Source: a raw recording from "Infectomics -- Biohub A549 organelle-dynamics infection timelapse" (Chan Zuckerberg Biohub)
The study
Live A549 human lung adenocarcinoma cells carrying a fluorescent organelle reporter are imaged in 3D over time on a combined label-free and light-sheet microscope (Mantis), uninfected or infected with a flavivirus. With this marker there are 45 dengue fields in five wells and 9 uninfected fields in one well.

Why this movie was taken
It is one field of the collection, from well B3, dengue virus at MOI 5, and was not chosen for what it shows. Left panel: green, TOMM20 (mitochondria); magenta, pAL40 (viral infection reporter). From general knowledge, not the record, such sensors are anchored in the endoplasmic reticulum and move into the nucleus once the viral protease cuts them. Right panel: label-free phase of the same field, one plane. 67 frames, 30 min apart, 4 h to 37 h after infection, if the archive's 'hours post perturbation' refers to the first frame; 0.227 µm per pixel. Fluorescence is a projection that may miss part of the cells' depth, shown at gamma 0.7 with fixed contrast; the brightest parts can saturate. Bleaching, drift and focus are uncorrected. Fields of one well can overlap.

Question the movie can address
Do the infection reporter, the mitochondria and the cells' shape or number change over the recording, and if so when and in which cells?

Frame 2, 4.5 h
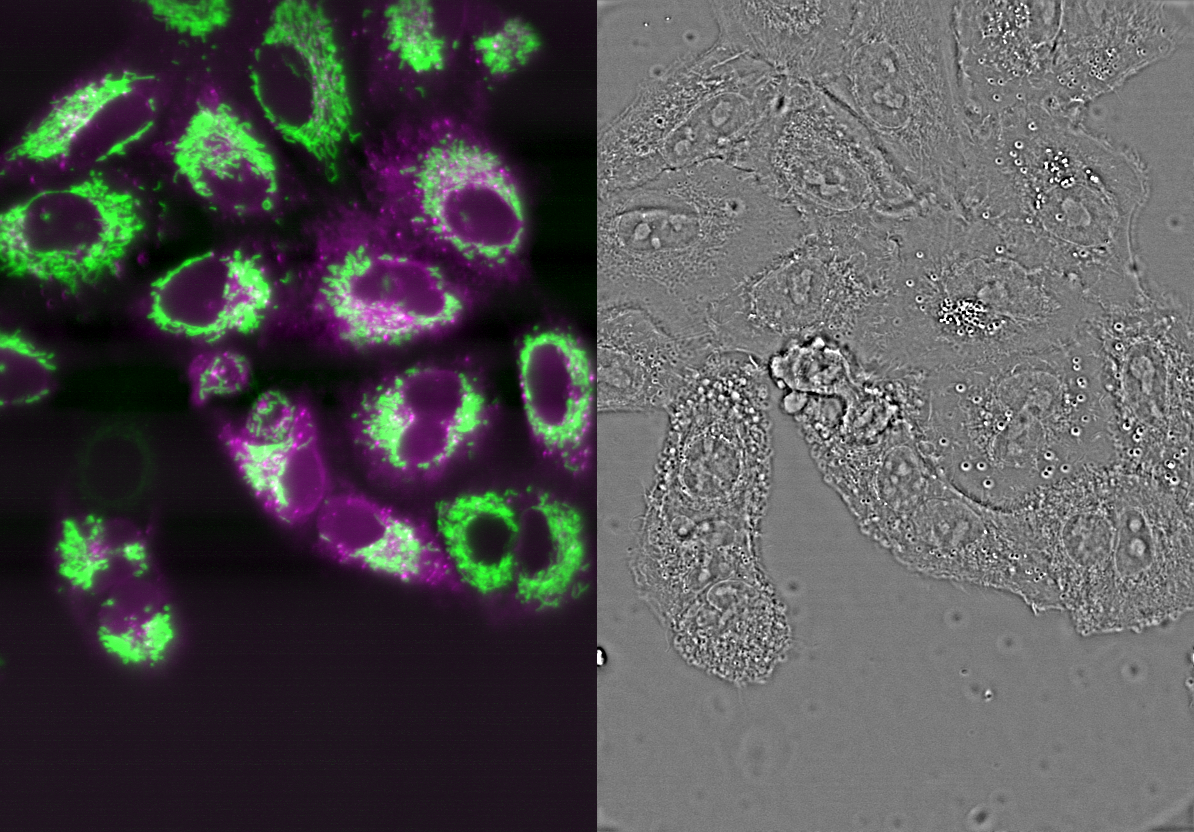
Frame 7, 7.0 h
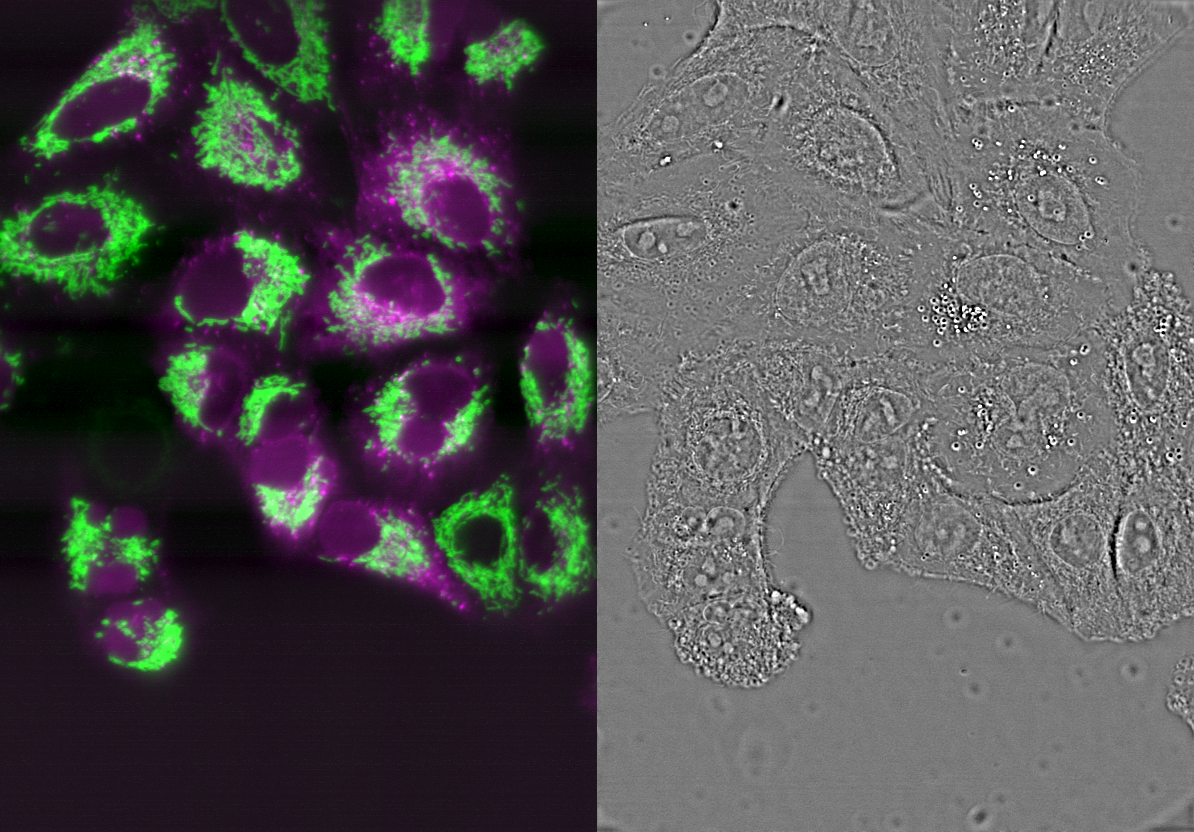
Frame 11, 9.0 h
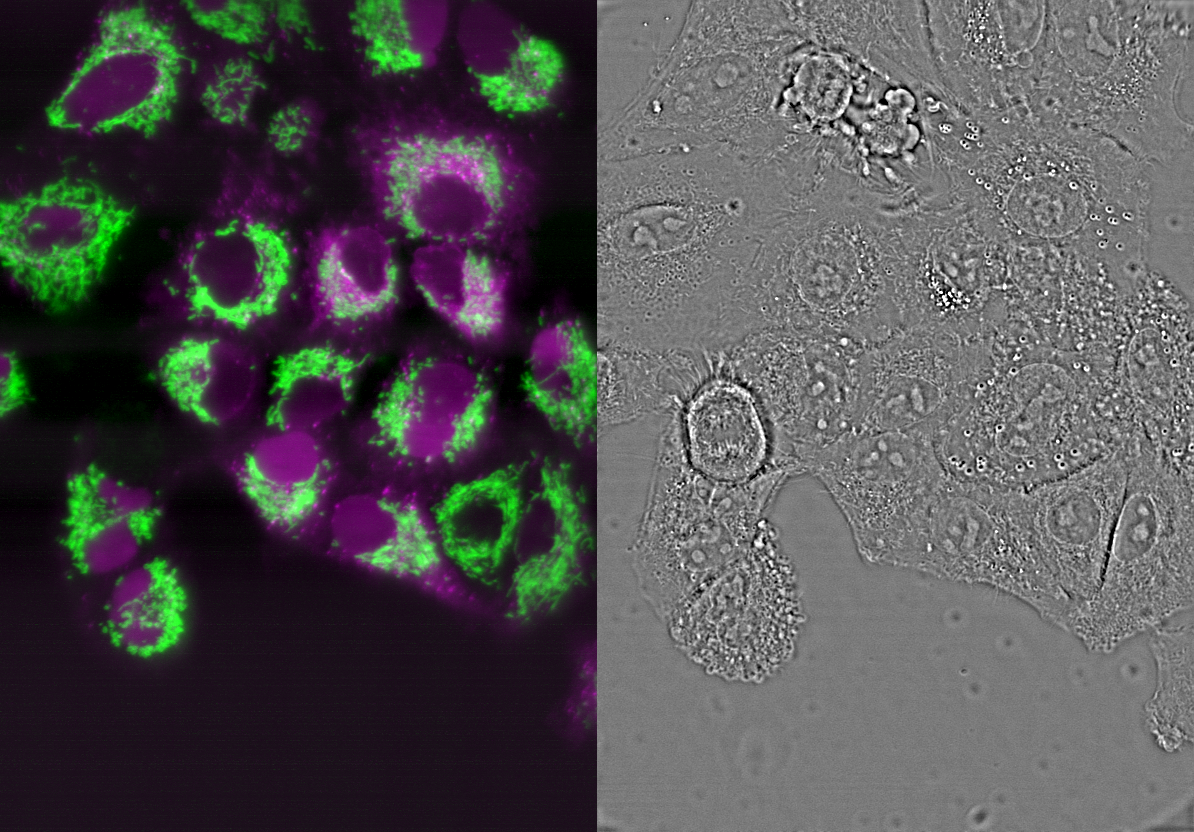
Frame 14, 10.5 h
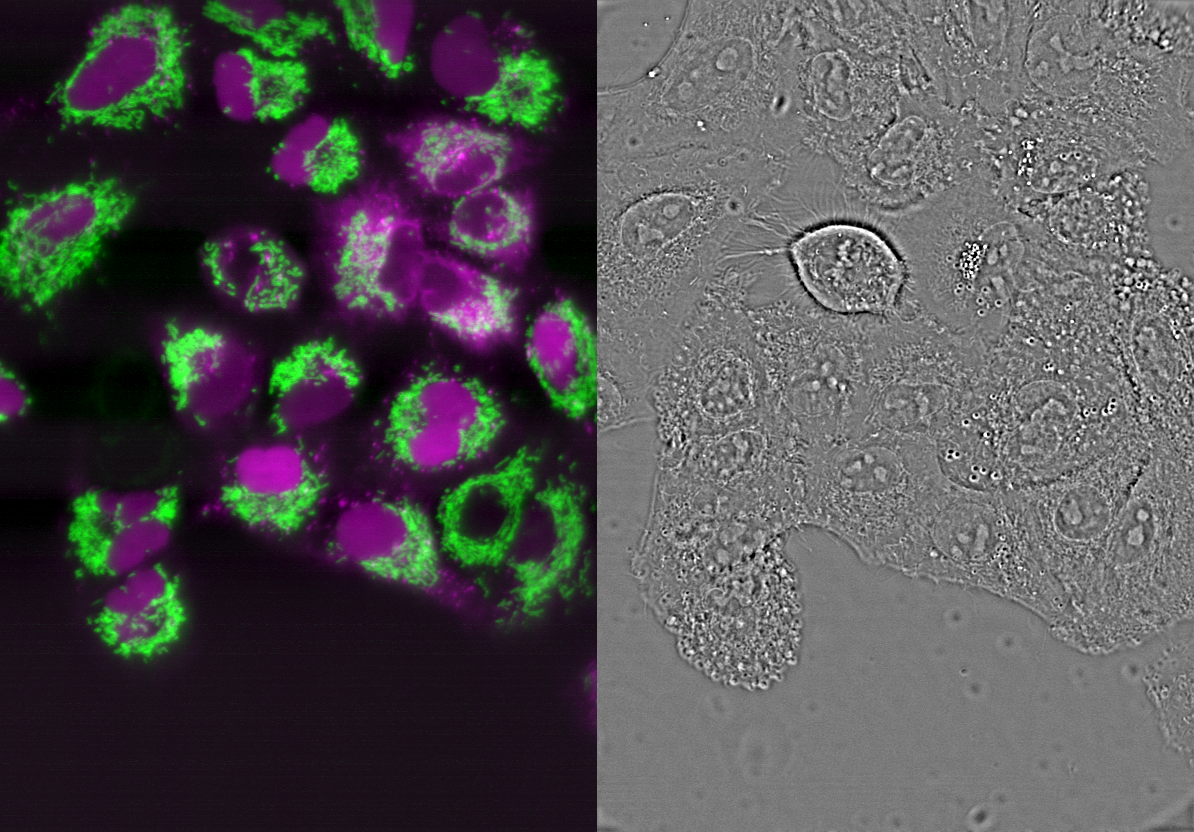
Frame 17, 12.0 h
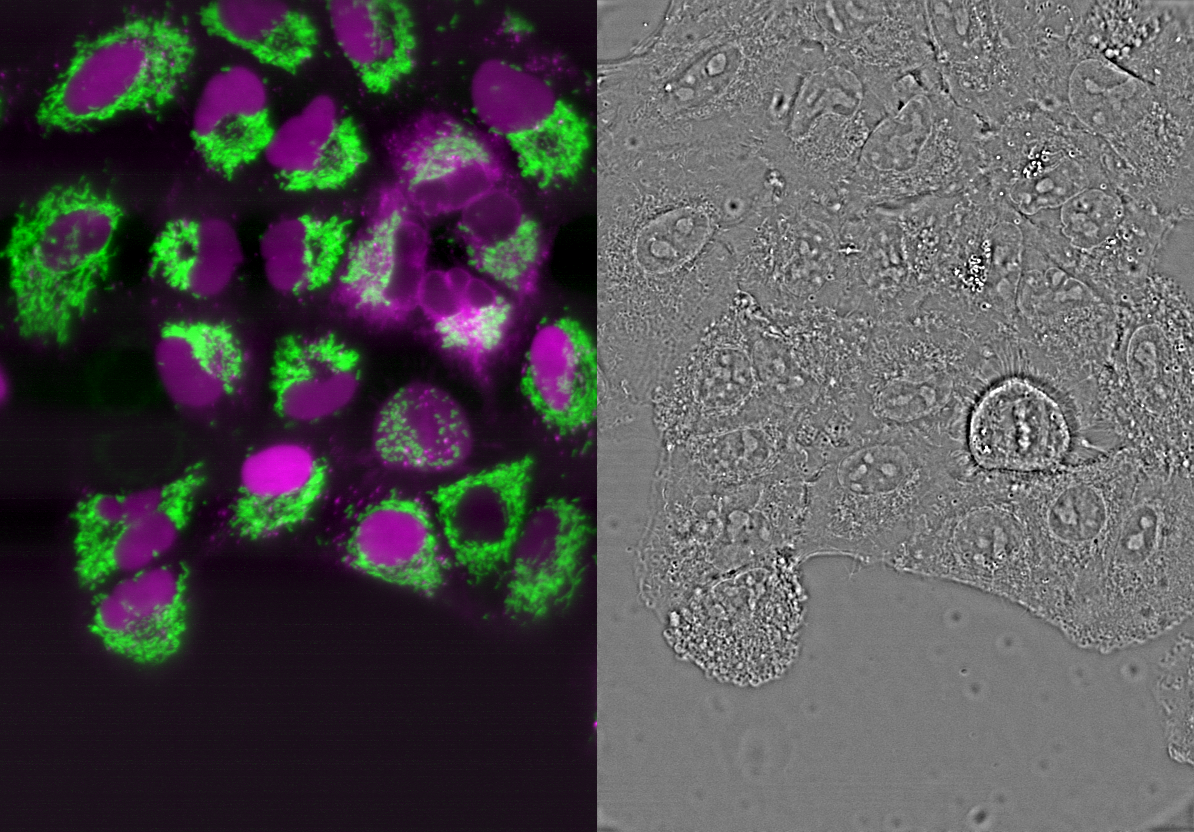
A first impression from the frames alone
Most reporter-positive daughters seem not to divide a second time, despite early divisions being common. Frames and notes: about seven divisions occur by 12.5 h, yet few second-generation divisions are seen by 37 h. The two daughters born at 4.5 h (the cell left of centre and the dim cell with the curved nucleus) show no division for about 32 h. The visible ring-cell daughter shows none for about 26 h, and the upper-pair daughters are not noted to divide. Two strong expressers in the same field do divide again, one cleaved (born about 8 h, anaphase about 32 h) and one uncut (born about 10.5 h, divides about 36 h), giving intermitotic times near 24-26 h. Inference: completing a mitosis already under way does not show that the next cycle is unaffected. Longer infection may delay G1 or S/G2, which would qualify the conclusion that infected cells keep cycling. Crowding, light dose and naturally variable cycles are alternatives.

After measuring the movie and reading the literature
Uninfected cells rarely divide twice either
Nine of the 11 daughter cells followed for a day or more in one dengue film did not divide again before it ended, but neither did 22 of 27 in three uninfected fields filmed the same way, so this film gives no good evidence that the virus is the cause.

A cell that has just divided needs a full cycle before it can divide again, so the number of second divisions in a 33 h film depends on how long that cycle is. The first reader saw few among dengue-infected daughters and suggested that infection may delay the next cycle. The sighting is right; the uninfected fields do not support the suggestion.

Three tests are missing. No second dengue field could be viewed (picture limit), births were not sorted by reporter onset, and there is no cell-cycle marker.

In the dengue movie six divisions fall fully in view by 12.5 h and give 12 daughters. Two of the 11 followed for at least 24.5 h divide again, after 24.5 and about 26 h; nine do not, including both cells born at 4.5 h. Missed mitoses are unlikely: in two visible mitoses the nuclear reporter signal falls to 0.47 and 0.46 of its running median, whereas seven undivided daughters never drop below 0.80. The tracker lost an eighth.

The decisive test was the one the first reader named. I viewed every frame of three uninfected fields of well A2. Of 27 daughters followed for at least 24.5 h, 22 did not divide again; five did, at about 25, 28.5, 32, 32 and 32 h. By 26 h, 2 of 9 dengue and 1 of 21 uninfected daughters had divided. A log-rank comparison permuted by family finds no deficit in dengue (observed minus expected +0.29, p = 0.74).

Some numbers point the other way. By 32.5 h it is 2 of 4 against 5 of 8; at 32 h, 0 of 2 dengue and 3 of 6 uninfected daughters at risk divided. With cut reporter only, one division is seen against 1.34 expected (by hand). These are too few to show an effect or to exclude one.

So the scarcity is what a slow, variable cycle gives when filming stops: daughters born at 8 to 12.5 h can be watched for at most 29 h, and four of five uninfected second divisions took 28.5 h or more. The length of the record, an excerpt of the cells' lives, can therefore produce it. The projection is a lesser worry, since dividing cells are plainly visible in it, but a mitosis out of depth or between frames cannot be fully excluded.

Why cycles are slow is untested. The nearest paper opened, on A549 lineages, has a 19 h control doubling time (PMC6039982); light can delay division, so imaging stress, reporter load or crowding may act on all fields. Reduced cell-cycle gene expression in dengue-rich Huh7 cells is in print. The record reports nothing on division. All control lineages come from one well and all lineages were scored by eye.

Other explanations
1. Dengue lengthens the next cycle or arrests daughters (the first reader's inference). For: 8 of 9 cut-reporter daughters undivided; two undivided at 32.5 h, past every uninfected division time seen; cut-only observed minus expected -0.34; PMC5826272 reports lower G1-S and G2-M gene expression late in dengue-rich Huh7 cells. Against: no overall shortfall (+0.29, p = 0.74); three uninfected daughters were also undivided at 32.5 h. A modest or late effect is not excluded: about 12%.
2. Shared light or reporter stress slows all cells. For: cycles longer than the published 19 h doubling; light delays division in other cells (PMC12738901). No unlit field exists, so untestable here. This would be a cause within the best explanation, about 50% as a contributor.
3. Crowding. A_2_002000 is a dense island with 0 of 5; A_2_000002 has 4 of 13. Density not measured; possible contributor. Density also differs between dengue and control fields, which could mask an infection effect.
4. Missed second divisions. Every frame was seen, and seven undivided daughters never drop below 0.80 where known mitoses fall below 0.5: about 3%. In controls a miss would only raise the uninfected count, which would favour rival 1.

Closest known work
Nearest: PMC6039982 (opened, passages read): lineage tracking of A549 cells by video, control doubling time 19 h. Same cell line and approach; a toxin, not a virus, and a short control run.
PMC5826272 (opened, passages read): single-cell RNA of dengue in Huh7; cells with high viral RNA are low in G1-S and G2-M markers late, no clear early effect of cell-cycle genes. Same virus; RNA snapshots in another cell line, no lineages.
PMC5303270 (opened, passages read): dengue and Zika cause extra centriolar foci and spindle defects in HeLa; fixed cells, no intermitotic times in the passages read.
PMC12738901 (opened, passages read): light delays division, dose and wavelength dependent, in CHO cells; no virus.
PMC9640912 (listing only, not opened): live dual reporter for dengue protease in single cells.
Left as new: nothing established. Birth-to-division times in reporter-marked dengue A549 cells were not found in print, but these few show no difference from uninfected cells.

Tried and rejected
Automated nearest-nucleus tracking of lineages: jumped between neighbours (D6 and D8 mothers) and lost D5a, so used only as a reporter-dispersal check. Viewing two further dengue fields and enlarged frames 37-67 of the main movie: refused at the picture limit; the main movie's later frames were seen only at the smaller size. Counting a lower-edge green cell in A_2_002000 as a 17 h second division: possible rounding at frame 40, identity unsure, censored at the time it became untrackable; counting it would raise the uninfected count to 6 and slightly favour an infection effect. A septum-like line in another green cell of that field (frames 25-28), with no mitosis seen, was treated as no division. Raw fractions were replaced by censored times permuted by family, because sisters are not independent. Stratifying by whether the reporter was cut before or after birth was not done; only a cut-only subset was compared, by hand.

